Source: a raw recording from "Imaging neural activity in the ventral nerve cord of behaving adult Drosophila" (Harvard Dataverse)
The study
The authors open the dorsal thorax of living adult flies, removing flight muscle and part of the gut, to image nerve cord neurons by two-photon microscopy while the tethered animal moves its legs on an air-supported ball.

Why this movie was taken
It is one of many trials recording what these ascending neurons, which project from nerve cord to brain, do during spontaneous behaviour. Left: x-z cross-section of the neck connective, about 26.6 µm wide (0.104 µm/px); vertical is depth, scale unknown. MAN split-GAL4 drives GCaMP6s (cyan, calcium) and tdTomato (red, activity-independent) in a dorsal and a ventral pair; spots are not individually identified, may include other axons, and left/right is unrecorded. Shifts or changes shared by both colours suggest tissue motion, which is uncorrected. Right: infrared side view, one snapshot per frame; yellow is a computed tint for pixels that moved; black where video is missing (before 0.7 s). 300 frames, 0.727 s apart, 0-217.3 s, each a mean of 2 scans, smoothed; steps and walking direction are not resolved. No air puff detected.

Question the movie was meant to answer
Does calcium in the labelled axons change during the trial, and is any change related to the fly's movements?

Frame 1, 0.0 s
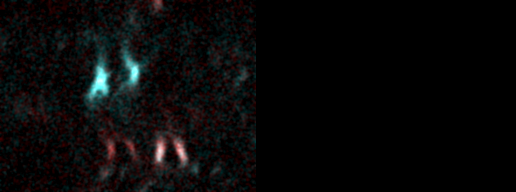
Ascending neurons carry information from the fly's nerve cord to its brain, and here their axons are cut in cross-section as they run through the neck connective. The MAN driver labels a dorsal and a ventral pair. In earlier work, activating moonwalker ascending neurons helped shift flies toward backward walking, probably by suppressing forward walking, but what these cells report during spontaneous behaviour is a separate question. When an axon fires, calcium enters through voltage-gated channels and binds GCaMP6s, which brightens and then fades over a second or more. Brief bursts therefore merge at this sampling, while tdTomato shows whether an axon has simply moved through the imaging plane. The trial asks whether calcium rises and falls with the fly's movements.

At the outset, two neighbouring profiles, probably the dorsal pair, are dominated by GCaMP6s with little visible tdTomato. Deeper, four thin profiles are dominated by tdTomato, two of them also carrying appreciable GCaMP6s; some may be other labelled axons. The strong GCaMP6s in the upper pair could mean elevated calcium, perhaps lingering from earlier activity, or simply high indicator expression. A single frame has no baseline to separate these, and with the behaviour video still missing, what the fly is doing is unknown.

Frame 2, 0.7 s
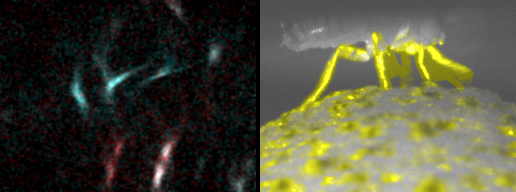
The fly's legs are moving and the ball surface is turning beneath them, as the motion tint along the legs and on the ball's markings shows, so the animal is probably walking. The neck connective is moving too. The probable dorsal axons are drawn into thin, slanted streaks, while the tdTomato-rich ventral profiles are elongated and displaced deeper. Because the ventral profiles shift in both labels, this is tissue motion, probably caused by leg and body movements pulling on the nerve cord.

GCaMP6s in the dorsal pair looks weaker and more spread out, but with so little tdTomato there to normalise against, this cannot be read as a fall in calcium. The two ventral profiles keep the spacing of the earlier pairs, which suggests a correction: the four thin profiles at the start were probably two axons, each recorded twice as the connective shifted between the averaged scans.

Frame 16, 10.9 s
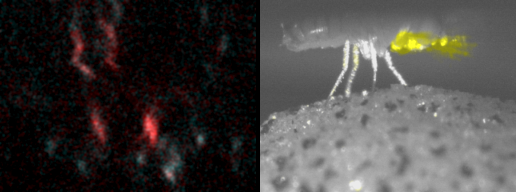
Calcium in the probable dorsal axons falls over this interval as the fly goes from walking to standing, while one ventral axon rises first and fades later. At 1.5 to 2.2 s, with the legs and ball moving vigorously, GCaMP6s dominates both dorsal axons. The ventral axon that was tdTomato-rich at 0.7 s is GCaMP6s-dominated by 1.5 s and stays so until about 6 s. The dorsal pair has already passed balance by 5 s, while the legs are still moving. The ball stops at about 8 s, and by 9.4 s tdTomato dominates all four profiles. Four legs now stand on the ball while the others, probably the forelegs, move in the air, perhaps grooming.

Motion distorts both labels together, so it does not easily explain this change in their balance. Some nearby profiles keep their GCaMP6s, which argues against general dimming. Less firing followed by calcium clearance is the likely cause. The second ventral axon, always richer in tdTomato, also loses its modest early GCaMP6s.

tdTomato is now clear in the dorsal axons, so their strong early GCaMP6s probably reflected raised calcium rather than high expression. The staggered ventral and dorsal time courses suggest partly separate inputs, but one transition cannot show whether walking itself drove either.

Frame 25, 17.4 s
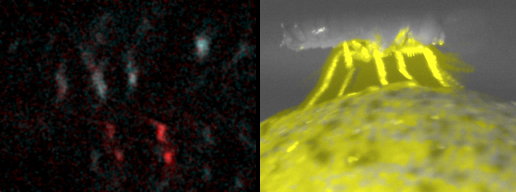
Calcium rises again in the probable dorsal axons just after the fly bursts back into movement. The legs and ball are already moving at 16.7 s while tdTomato still dominates all four axons. By 17.4 s GCaMP6s has climbed to near balance with tdTomato in the dorsal pair, while tdTomato still dominates the ventral ones. The visible rise therefore follows movement onset by one frame, about 0.7 s. Because GCaMP6s reports firing with a lag, the axons could still have begun firing before the legs moved.

The preceding pause is a useful comparison. From about 9 to 15.3 s movement was confined mainly to the front of the fly, first airborne legs, probably the forelegs, and then a small part beneath the head, possibly the proboscis. The ball was still, and none of the four axons showed a clear calcium rise. Limited movement at the front therefore seems insufficient, and the dorsal axons may instead follow walking or general arousal. Tissue motion is an unlikely cause: at 15.3 s it duplicated profiles, as it probably does now, yet tdTomato stayed dominant.

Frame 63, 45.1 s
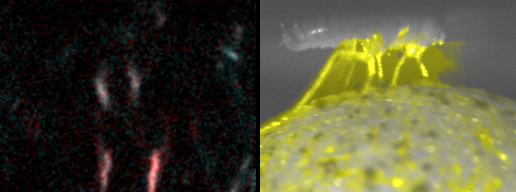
The probable dorsal axons undergo a calcium surge much stronger than the rise at 17.4 s, and then recover. At 21.8 s, with the ball nearly still and movement confined to airborne legs, tdTomato leads in these axons again and dominates by 23.3 s. GCaMP6s recovers modestly at 26.9 s as the legs move, but tdTomato dominates once more at 30.5 to 31.3 s despite vigorous leg and ball movement. GCaMP6s reaches balance at 32.0 s and leads by 32.7 s, just as the ball slows and the legs bend and splay. It dominates by 33.4 s and through 40.7 s as fast movement resumes, before falling to near balance with tdTomato by 45.1 s while the legs still move. Stronger firing, then calcium clearance, is the likely cause.

One ventral axon gains GCaMP6s more gradually and reaches balance at 35.6 s, while its partner stays tdTomato-dominated. Tissue motion bends and duplicates profiles, but cannot easily shift the label balance so selectively.

The 31.3 s frame weakens the simple walking explanation: movement alone does not guarantee high calcium. The surge begins during a change of action, so these axons may follow particular movements, effort or arousal. The airborne legs arise at the end opposite the segmented abdomen and reach forward, so they are probably forelegs.

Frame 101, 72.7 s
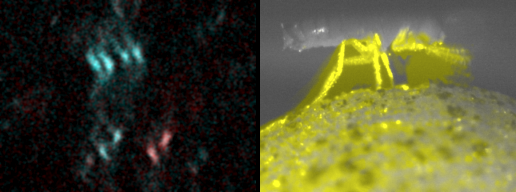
Calcium in the probable dorsal axons drains and returns twice in this interval. Both axons are GCaMP6s-dominated at 48.0 to 50.1 s, but the fly then stops, with only airborne legs moving from 51.6 to 52.3 s, and they slide to balance and lean toward tdTomato by 53.8 s. GCaMP6s returns by 55.2 s, after the legs and ball restart, and mostly holds to 65.4 s, through a brief bent-leg stop at 56.0 s. It then falls to tdTomato-leaning by 69.0 s and surges again by 71.2 to 72.7 s. Their shared rise and fall suggests common input, with lulls in firing followed by renewed calcium entry.

One ventral axon leads the last surge. At 69.8 s one displaced copy of it is already GCaMP6s-dominated, and by 70.5 s the axon is strongly so, while the dorsal pair is only climbing to balance. Its partner remains tdTomato-dominated. This order cannot come from displacement, and it argues that the ventral axon has partly separate input rather than being recruited only by stronger dorsal drive.

The pause at 51.6 to 53.1 s fits clearance when walking stops. At 68.3 s, though, the ball is streaked by fast rotation while dorsal calcium is low, and the later surge coincides with the ball slowing, so these axons do not simply report movement vigour.

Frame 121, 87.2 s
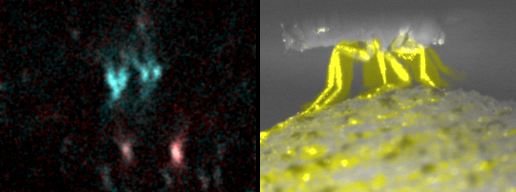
Calcium in the probable dorsal axons drains and then surges back around a brief pause in movement. Both axons are GCaMP6s-dominated at 74.9 s, paler at 77.8 s while the legs still move, and briefly rich again at 78.5 to 79.2 s. The ball stops at about 81 s, and they reach near balance with tdTomato by 82.1 s, when only an airborne leg moves. The legs and ball are moving again by 82.9 s while dorsal calcium is at its lowest. GCaMP6s dominates by 84.3 s, about 1.5 s later, and remains high at 87.2 s. The visible rise thus follows movement onset, as at 17.4 s, although indicator lag leaves the order of firing open. Onset or arousal may matter more than ongoing vigour.

The ventral axon that led the surge near 71 s is near balance at 74.9 s, regains some GCaMP6s at 79.2 s, then leans toward tdTomato and does not join the new surge. Its partner, always tdTomato-dominated, also loses GCaMP6s by 81.4 s, so both ventral axons probably lose calcium as movement stops. The failure to rejoin weakens the idea that strong dorsal drive alone recruits the ventral axon, and favours partly separate input.

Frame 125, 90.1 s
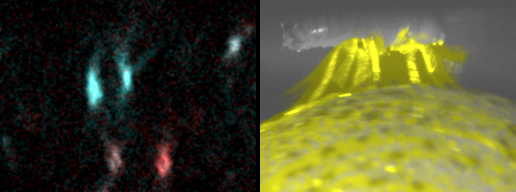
The probable dorsal axons hold their calcium high as the fly keeps moving, so the surge that appeared by 84.3 s now outlasts movement onset by about 7 s. Both axons remain GCaMP6s-dominated throughout, even when connective motion bends or duplicates them. Earlier, GCaMP6s weakened visibly within about 3 s while the legs still moved, so continued firing probably sustains calcium here, although slow clearance after a strong burst could contribute. An onset-only response now looks less likely.

By 90.1 s the legs sweep through many positions and the ball is streaked by fast rotation. At 68.3 s similarly fast rotation coincided with low dorsal calcium, so speed alone still does not predict activity; walking direction or internal state may matter.

Neither ventral axon joins in strongly. One stays tdTomato-dominated, though with more GCaMP6s than during the pause at 82.1 s, while its partner hovers closer to balance without a lasting rise. Another profile, brought into view by motion, carries both labels, arguing against a general GCaMP6s gain.

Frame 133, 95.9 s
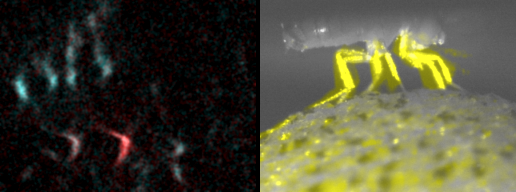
Calcium in the probable dorsal axons falls while the fly is still moving fast, then rises as it slows and changes leg posture. Both axons remain GCaMP6s-dominated at 90.8 s, pale by 92.3 s and reach near balance with tdTomato by 93.8 s, when fast rotation still streaks the ball. Firing probably dropped and calcium cleared over about 3 s, so whatever sustained the surge ended before the movement did.

By 95.2 s the ball has slowed, and by 95.9 s the legs are sharply bent in a new stance while GCaMP6s dominates the dorsal axons again. Motion has duplicated them, and one displaced copy of each is richer in GCaMP6s than the other, so the averaged scans may have caught calcium entering. Renewed firing is likely, because the ventral partner stays tdTomato-dominated. The other ventral axon stays near balance, without a lasting rise.

A rise during slowing further weakens a simple speed code. The axons may respond to changes of action or posture, though a single coincidence cannot establish this.

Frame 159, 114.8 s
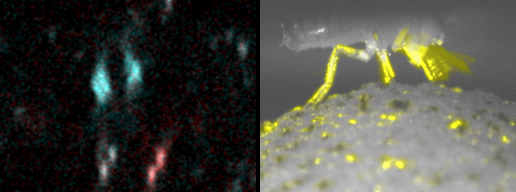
Calcium in the probable dorsal axons drains and then surges strongly once the fly stops its airborne leg movements and re-engages its legs with the ball. At 98.8 s the fly stands almost motionless while both axons keep some GCaMP6s, perhaps calcium still clearing. By 102.5 s they lean toward tdTomato despite fast leg and ball movement, again arguing against a speed code. At 108.3 s, with only the airborne legs moving (probably foreleg grooming), tdTomato dominates all four axons.

At 111.2 s the legs and ball are moving while tdTomato still dominates the dorsal pair. At 111.9 s one displaced copy of each dorsal axon is GCaMP6s-rich and the other tdTomato-leaning, so the averaged scans may straddle the onset of calcium entry, within about 0.7 s of visible movement. By 112.7 s, with the ball slowing and the legs bent, GCaMP6s dominates, and by 114.8 s strongly so, although the ball is nearly still. Both ventral axons gain too: one reaches balance and its partner pales while staying tdTomato-rich. Strong firing, possibly linked to changing action or posture, is likely, though arousal remains possible.

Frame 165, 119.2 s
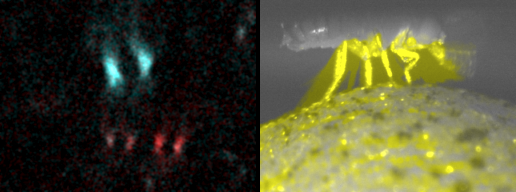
The probable dorsal axons hold their calcium high through walking-like movement, a short pause and renewed movement. Both stay GCaMP6s-dominated while the legs and ball move fast at 115.6 s, while the fly stands nearly still at 117.0 to 117.7 s with mainly one end's legs shifting, and once vigorous movement resumes by 118.5 s. Continued firing probably sustains calcium for these 4 s, since it earlier drained within about 3 s. The pause is short enough, though, for slow clearance to bridge it, so this does not show that the axons fire during standing.

Both ventral axons lose the gain they made at 114.8 s. One, close to balance with tdTomato until about 117.0 s, leans toward tdTomato by 117.7 s and remains so as movement resumes. Its partner, always tdTomato-richer, shifts further toward tdTomato over the same seconds. Motion still bends and duplicates the axons, but the duplicated ventral profiles agree at 119.2 s, so calcium probably cleared in the ventral pair while it stayed high in the dorsal pair, again suggesting partly separate input. A sustained state such as arousal would fit the dorsal pair, but remains a guess.

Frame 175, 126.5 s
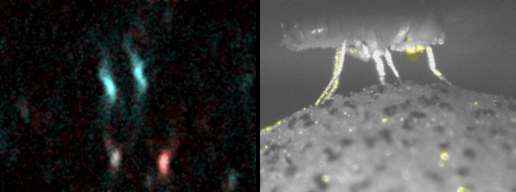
The probable dorsal axons keep their calcium high through a second pause, renewed movement and another stop, extending the elevated state to about 14 s since 112.7 s. Both stay GCaMP6s-dominated while the ball is nearly still at 121.4 s, during fast rotation at 122.8 s, and at 126.5 s, when the fly stands almost motionless. They look fainter around 124 to 125 s, but motion is splitting their profiles then, and they are compact and bright again by 126.5 s. Because calcium earlier drained within about 3 s, repeated firing probably sustains it, although slow clearance could bridge each brief stop. A lasting state such as arousal fits, but so do repeated movement bouts.

The ventral pair regains calcium. One axon leans toward tdTomato until about 122 s, then moves close to balance from 122.8 s and stays there. Its partner gains GCaMP6s more weakly and remains tdTomato-dominated. The dorsal pair shows no matching step, so a general GCaMP6s gain or displacement is an unlikely cause. This gain coincides with renewed movement, unlike at 118.5 s, so movement alone does not predict ventral recruitment.

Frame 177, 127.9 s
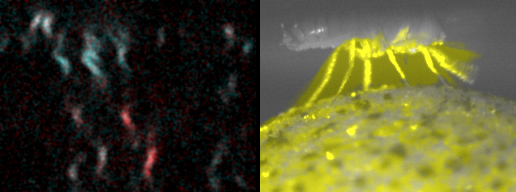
The fly breaks its brief stop and returns to vigorous, probably walking, movement, while the probable dorsal axons keep their raised calcium without a clear further rise. From nearly motionless at 126.5 s, it has its legs and the ball moving fast by 127.2 s. The dorsal axons are GCaMP6s-dominated before and after this onset, so their calcium was already high when the bout began. They look fainter and paler afterwards, but the connective is deforming, which spreads each axon's light and by 127.9 s duplicates the profiles, so this is not good evidence of clearance. A small burst of firing at onset could also be hidden by this blurring or by calcium left from earlier activity.

The ventral pair is clearly doubled at 127.9 s. Both copies of one axon remain tdTomato-dominated, while those of its partner stay near balance, so neither is newly recruited by this onset. Other profiles carrying both labels, probably additional axons, have been pulled into view.

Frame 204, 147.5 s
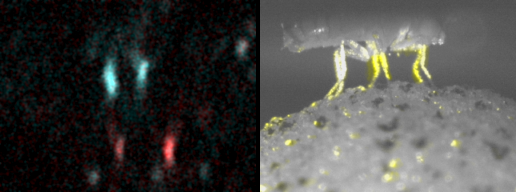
The probable dorsal axons and one ventral axon follow different calcium time courses here, further evidence of at least partly separate input. The dorsal pair, moderately GCaMP6s-rich at 130.8 s when the ball is still and mainly an airborne leg moves, drains to balance by 132.3 s, then recovers once vigorous movement resumes and stays GCaMP6s-rich to about 140 s. It falls to balance by 141.7 to 143.2 s while the fly still moves. The ventral axon, tdTomato-dominated at 134.4 s, climbs to near balance at 138.1 s alongside the high dorsal signal. It peaks at 140.3 to 141.0 s as dorsal calcium is falling, and returns to balance after it. The ventral peak thus lags rather than mirrors the dorsal one. Its partner pales but stays tdTomato-dominated. Motion bends and duplicates the axons, but would not easily offset their label balances in time.

By 147.5 s the ball is nearly still, the legs are sharply bent with only small movements, and GCaMP6s strongly dominates both dorsal axons again, while the ventral axon leans back to tdTomato. Renewed firing is likely. Dorsal calcium was also raised in this bent stance at 95.9 and 114.8 s, so the axons may respond to stopping, posture or leg effort, whereas the ventral axon's gain came during movement.

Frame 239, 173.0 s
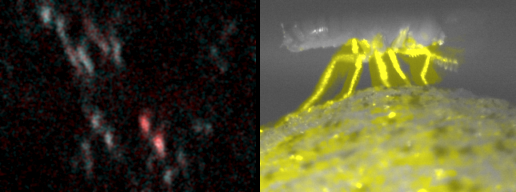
The probable dorsal axons lose and regain calcium twice, and the second surge fades while the fly holds its bent-leg stance. The pair is near balance with tdTomato at 151.9 s as walking-like movement resumes, GCaMP6s-dominated at 153.4 to 154.8 s in the midst of it, and back at balance by 155.5 to 156.3 s as the fly stops and moves only its airborne legs. GCaMP6s then climbs through slow, intermittent ball movement with bent legs and dominates strongly by 162 to 164.2 s. The ball is still from 165.0 s, and by 168.6 s most legs hold the same posture, yet the dorsal axons are near balance. Posture alone therefore cannot sustain firing; entering the stance or a brief leg effort fits better.

As dorsal calcium falls, one ventral axon goes from tdTomato-dominated to GCaMP6s-dominated by 168.6 s while its partner does not, strong support for partly separate input. The fly is then nearly still apart from a small part beneath the head, possibly the proboscis, so this axon's gain does not require walking. It fades toward tdTomato by 171.5 s. Vigorous movement resumes at 172.3 s with tdTomato still dominating the dorsal axons, which move toward balance by 173.0 s.

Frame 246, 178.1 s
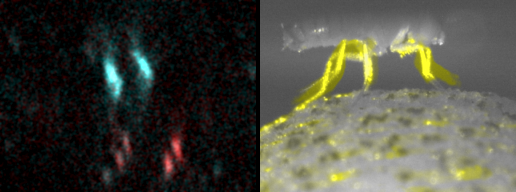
Calcium surges in the probable dorsal axons while the fly is still moving vigorously, then stays high as it settles back into a bent-leg stance. Movement resumed at 172.3 s, when tdTomato still dominated both axons. They shift from near balance at 173.0 s to GCaMP6s-dominated by 173.7 to 174.4 s, with legs and ball moving fast. GCaMP6s dominates more strongly by 176.6 s, after the ball has slowed and the legs have bent, and remains high at 178.1 s with some legs still shifting. Renewed, probably continuing firing would explain this; their duplicated profiles agree at 177.3 s.

Because this rise precedes the stance, posture did not trigger it. The visible calcium follows movement onset by about a second, so the axons may respond to resumed movement, and the further increase may come with the transition toward stopping.

The ventral axon near balance at 173.0 s leans toward tdTomato by 178.1 s, while its partner stays tdTomato-dominated. Its calcium is probably clearing as dorsal calcium rises, again favouring partly separate input.

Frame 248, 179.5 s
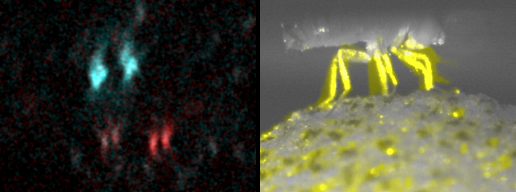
The probable dorsal axons keep their calcium high as the fly breaks off its brief settling and moves vigorously again. At 178.1 s the ball was almost still. By 178.8 s the ball is turning and the legs are sweeping to new positions, and both continue to move at 179.5 s. Both axons stay GCaMP6s-dominated throughout. They look thinner and fainter at 178.8 s, but the connective is deforming and splitting their profiles, and they are compact and bright again 0.7 s later, so this is not clearance.

This onset brings no clear extra rise, as at 127.2 s, when calcium was also already high. The elevated state has now lasted about 6 s across movement, slowing and movement. That probably reflects repeated firing and fits a lasting state such as arousal better than a response to stopping alone, although calcium left over from the earlier burst could bridge this short gap.

The ventral axons do not join in: both copies of one remain tdTomato-dominated, and its partner's slight paling is too small to count as recruitment.

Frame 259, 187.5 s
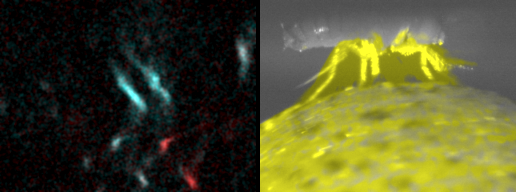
Calcium in the probable dorsal axons drains during a pause and surges again after vigorous, probably walking, movement resumes. At 181.0 s the ball is still and the legs are planted in the bent stance, with movement mainly in a small part beneath the head, possibly the proboscis; both axons are GCaMP6s-dominated. They pale by 183.1 s and reach balance with tdTomato by 183.9 to 184.6 s, as expected if firing stopped and calcium cleared. The stance persists throughout, so holding the legs bent again fails to sustain them.

At 184.6 s the legs and ball are already moving; GCaMP6s recovers by 186.0 s and strongly dominates by 187.5 s, amid fast ball rotation. Here the visible calcium rise follows movement onset, although GCaMP6s lag and coarse sampling leave the order of firing unresolved. This decline weakens the last note's arousal reading and favours repeated movement-linked firing.

One ventral axon, tdTomato-leaning until 186.0 s, reaches balance by 186.8 s and passes it by 187.5 s in both displaced copies, while its partner stays tdTomato-dominated. Selective calcium entry is therefore likelier than motion; this time it accompanies the dorsal surge, so the inputs may be partly shared.

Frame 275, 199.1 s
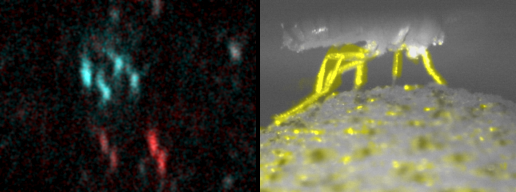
Calcium in the probable dorsal axons drains during another pause, then surges once the legs and ball are moving again, repeating the sequence just seen. Both axons are still GCaMP6s-dominated at 191.1 s, when the ball has stopped and only airborne legs move, but reach near balance with tdTomato by 193.3 s and lean toward tdTomato by 194.8 s. This fits calcium clearing after firing falls, with airborne-leg movement failing to sustain it.

At 195.5 s the legs and ball are moving while dorsal calcium is still low; by 196.2 s GCaMP6s dominates both axons, strongly by 197.0 s. The legs are already bent and the ball turning slowly at 196.2 s, so the surge and the stance appear together and cannot be ordered, unlike near 174 s. GCaMP6s stays high to 199.1 s as the hindlegs sweep backward and the ball slows, with both copies of each axon agreeing. Firing probably accompanies renewed movement, or leg effort against the ball.

The ventral axon recruited at 187.5 s returns to tdTomato dominance by 193.3 s. It regains a little GCaMP6s with this surge but stays tdTomato-leaning, and its partner does not change clearly. Its earlier coincidence with the dorsal pair is thus weak evidence for shared input.

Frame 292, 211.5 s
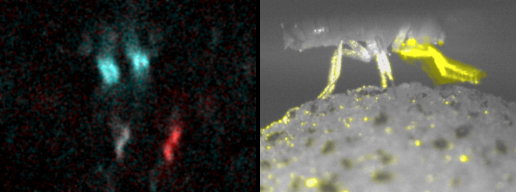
The probable dorsal axons hold their calcium high for about 14 s after the surge at 197.0 s, through repeated switches between movement and brief pauses. They pale at 201.3 s amid fast leg and ball movement, but the connective is deforming then, so this may be spread light or a brief lull. GCaMP6s dominates again at 203.5 s, when the ball slows and airborne legs move, and through two further bursts of movement, near 205 s and 207 to 208 s, separated by a short stop. Since calcium earlier drained within about 3 s, repeated firing probably sustains it.

The ball is nearly still at 209.3 s but turns again at 210.0 to 210.8 s. At 211.5 s it has only just stopped, with mainly airborne legs moving, and both axons are compact and strongly GCaMP6s-dominated. No pause in this stretch lasts longer than about 1.5 s, so slow clearance could bridge each one, and firing during the stops is not shown.

One ventral axon reaches balance at 202.8 s, near 207.9 s and again at 210.8 to 211.5 s, leaning back toward tdTomato in between. Its partner stays tdTomato-dominated, so small selective calcium entry is likelier than motion. These gains come during ball movement or just as it ends.

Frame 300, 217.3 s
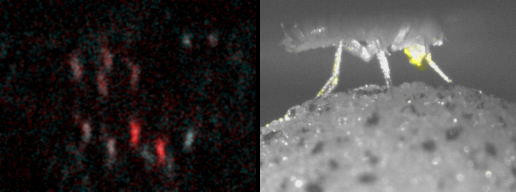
Calcium in the probable dorsal axons clears as the fly stands with the ball still. Airborne legs, probably grooming forelegs, move until about 214.4 s; after that movement is mainly in a small part beneath the head, possibly the proboscis. Both axons stay strongly GCaMP6s-dominated until 212.2 s, pale by 213.7 s, reach balance with tdTomato by about 215 s and lean toward tdTomato by 216.6 s. The decline starts within about 2 s of the ball stopping and takes 3 to 4 s to reach balance, as expected if firing ended with the movement and calcium then cleared. Neither airborne-leg movement nor the later movement at the head sustains it.

One ventral axon turns tdTomato-leaning by 213.7 s, then jumps back to near balance by 215.9 s while dorsal calcium falls. At 217.3 s motion duplicates all four axons, but their copies agree and the partner stays tdTomato-dominated, so selective calcium entry is likely. This gain comes during standing, so the axon does not depend on ball movement.

As the movie ends, dorsal calcium has clearly changed throughout, often rising around movement bouts and falling during pauses, but without tracking speed or movement one-to-one.

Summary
The labelled ascending axons carry nerve-cord activity to the brain. Firing admits calcium, which brightens GCaMP6s, while tdTomato stays as a reference when leg and body movements displace the connective. The two probable dorsal axons rose and fell together. Their calcium was high at about 2 s, drained by 9.4 s as the fly came to stand, and returned to balance with movement at 17.4 s. Strong surges followed, beginning near 32.7, 48, 55, 71, 84.3, 112.7, 153, 162, 174, 187 and 196 s. Elevated states spanned walking-like bouts and short stops at 113-127 s and again at 196-212 s, probably through repeated firing. Calcium drained during pauses (53.8, 82, 108.3, 168-171, 184, 193-195 and 215-217 s), but also at 69, 93.8 and 142 s, while the fly moved fast. One ventral axon showed separate gains, sometimes before the dorsal pair (70.5 s) or as dorsal calcium fell (1.5-6 and 168.6 s). Its partner stayed tdTomato-dominated but also changed, more weakly.

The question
This movie answers the first part clearly: calcium changes in both probable dorsal axons and in both ventral axons. Between low and high moments the GCaMP6s:tdTomato balance spans roughly fivefold in one ventral axon and threefold in the other. Displaced copies of the same axon often agree in label balance, so motion alone is a poor explanation.

The second part is answered in outline. Dorsal calcium follows ball movement by about 1.5 s on average, with a modest correlation (about 0.36). It rises one or two frames after movement visibly resumes (17.4, 84.3, 111.9, 173.7, 196.2 s), and drains over about 3 to 5 s once the fly stands. Yet it was low during fast movement at 69, 93.8 and 102.5 s, and high at 114.8 and 126.5 s just after movement stopped. Indicator lag, coarse sampling and unresolved walking direction leave the cause and the order of firing open.

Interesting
1. The ventral axons behave asymmetrically: one reaches GCaMP6s dominance repeatedly, while its partner gains less, mostly before about 150 s. They share some of their changes, yet near 168.6, 187 and 215.9 s only one responds. This could reflect one-sided input, such as turning, unequal indicator expression, or a profile that is not a MAN. Confidence in the difference is high; in its meaning, low. Trace the axons, calibrate GCaMP6s and record turning at higher speed.

2. Several dorsal surges began as the ball slowed and the legs bent (32.7, 95.9, 112.7, 162, 196.2 s), though the rise near 174 s came first and calcium fell while the stance was held at 165-169 and 181-184 s. In other flies, MANs respond more prominently to pushing on the ball and backward walking than to forward walking (PMC10076225), so leg effort against the ball is a good candidate here, but neither pushing nor direction is resolved. Confidence is moderate. Track joints and ball force, and compare stops with and without this stance.

3. Airborne-foreleg movement, probably grooming, accompanied falling or low dorsal calcium, but calcium also fell in pauses without it (166-169, 181-184 s). Standing itself may be what matters, with input specific to whole-body action. Confidence is moderate for the pattern, low for the mechanism. Evoke grooming with dust or optogenetics, and compare flies with and without the ball.

